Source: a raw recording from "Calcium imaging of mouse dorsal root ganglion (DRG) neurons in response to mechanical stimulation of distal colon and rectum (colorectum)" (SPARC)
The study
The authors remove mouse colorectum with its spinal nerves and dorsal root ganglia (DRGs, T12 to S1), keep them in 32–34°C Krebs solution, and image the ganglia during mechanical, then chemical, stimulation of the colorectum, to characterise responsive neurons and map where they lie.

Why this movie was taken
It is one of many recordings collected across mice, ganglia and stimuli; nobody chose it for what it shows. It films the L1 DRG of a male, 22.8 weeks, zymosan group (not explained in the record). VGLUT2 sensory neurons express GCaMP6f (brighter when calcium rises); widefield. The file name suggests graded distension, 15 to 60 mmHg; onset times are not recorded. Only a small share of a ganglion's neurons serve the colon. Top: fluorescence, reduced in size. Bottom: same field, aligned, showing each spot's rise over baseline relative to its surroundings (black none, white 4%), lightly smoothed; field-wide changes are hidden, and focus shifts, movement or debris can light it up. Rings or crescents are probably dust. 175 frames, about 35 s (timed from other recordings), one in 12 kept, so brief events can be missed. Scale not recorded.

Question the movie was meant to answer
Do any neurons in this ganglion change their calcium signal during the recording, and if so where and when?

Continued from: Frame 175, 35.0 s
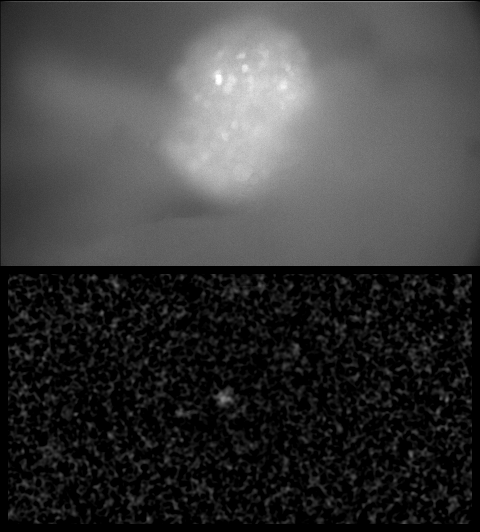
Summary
DRG neurons relay spikes from peripheral endings to the spinal cord. Spikes that invade the soma open calcium channels, so GCaMP6f brightens, then dims as calcium is cleared. In this L1 ganglion most neurons stayed at baseline, and a handful acted on separate schedules. A soma near the edge, after two weak rises at 1.2 and 2.8 s, climbed from 3.2 s to about 8% at 4.6 to 4.8 s and was back by about 6 s, as a spike burst would produce. A waist neuron fired three brief bouts of up to 2%, at 8.2 to 9.3, about 16.3 to 19.1 and 32.4 to 34 s. A far-margin soma loaded slowly from 9 s, held about 4% from 13.5 to 18 s, then declined in stages until about 24 s. A weaker one in the other half rose from 9 s, peaked at 14.3 s and cleared by about 17 s. A mid-ganglion one climbed from about 26 to 27 s and held 1.5 to 2% to the end. The ganglion was displaced slightly at 7.8 to 10.3 and 12.5 to 17.1 s, then clearly at 18.7 to 23.3 and 25.1 to 29.8 s. Crescents inside and outside it then were fixed dust, and could have hidden weak responses.

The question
Yes. The edge soma changed very probably (about 3.2 to 5.6 s, best at 4.0 and 4.8 s): confined to one cell, reversible, in still tissue. The waist neuron is also very probable, because its signal recurs at one spot, apart from movement, and the same soma fires in a shear-flow recording of this ganglion. The far-margin soma is probable (strong at 16.5 s, a trace at 23.5 s); it moves with the tissue, but an attached particle is not excluded. The other-half soma (best near 14 s) and the mid-ganglion soma (30.2 to 35.0 s) are weaker but probable once fixed dust is allowed for. Crescents, as at 26.4 s, are not firing. Broad recruitment was not seen. Pressure was not recorded, so none of these signals can be firmly tied to distension, and silent neurons may have fired too little to detect.

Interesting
1. The ganglion's movement may be a record of the stimulus. Four displacements, growing from slight to about a soma's width, end 6 to 7 s apart, the last two lasting nearly 5 s. They recur at the same times in another distension recording of this ganglion, while its shear-flow recordings show a smaller, different movement. Similar preparations use 5 s steps of 15 to 60 mmHg (PMC6513768). Confidence is high for movement, moderate that pressure steps pull the nerves. Logging pressure beside the image would test this.

2. If so, the activity follows the steps poorly. The edge soma burst before any displacement, the waist neuron fired in and out of them, the far-margin soma loaded across several, and the mid-ganglion soma stayed high after the last. These may be spontaneously active neurons, or ones serving other targets; confidence is low to moderate. Repeated time-stamped distensions, then cutting the colonic nerve, would show which activity depends on the colon.

3. The brightest somata kept similar relative intensities throughout. They may express more GCaMP, have raised resting calcium or be damaged; slow or shared changes would be hidden. Confidence is moderate for steadiness, low for the reason. A calcium-independent reference dye, a viability dye and nerve stimulation would show which cells can still respond.

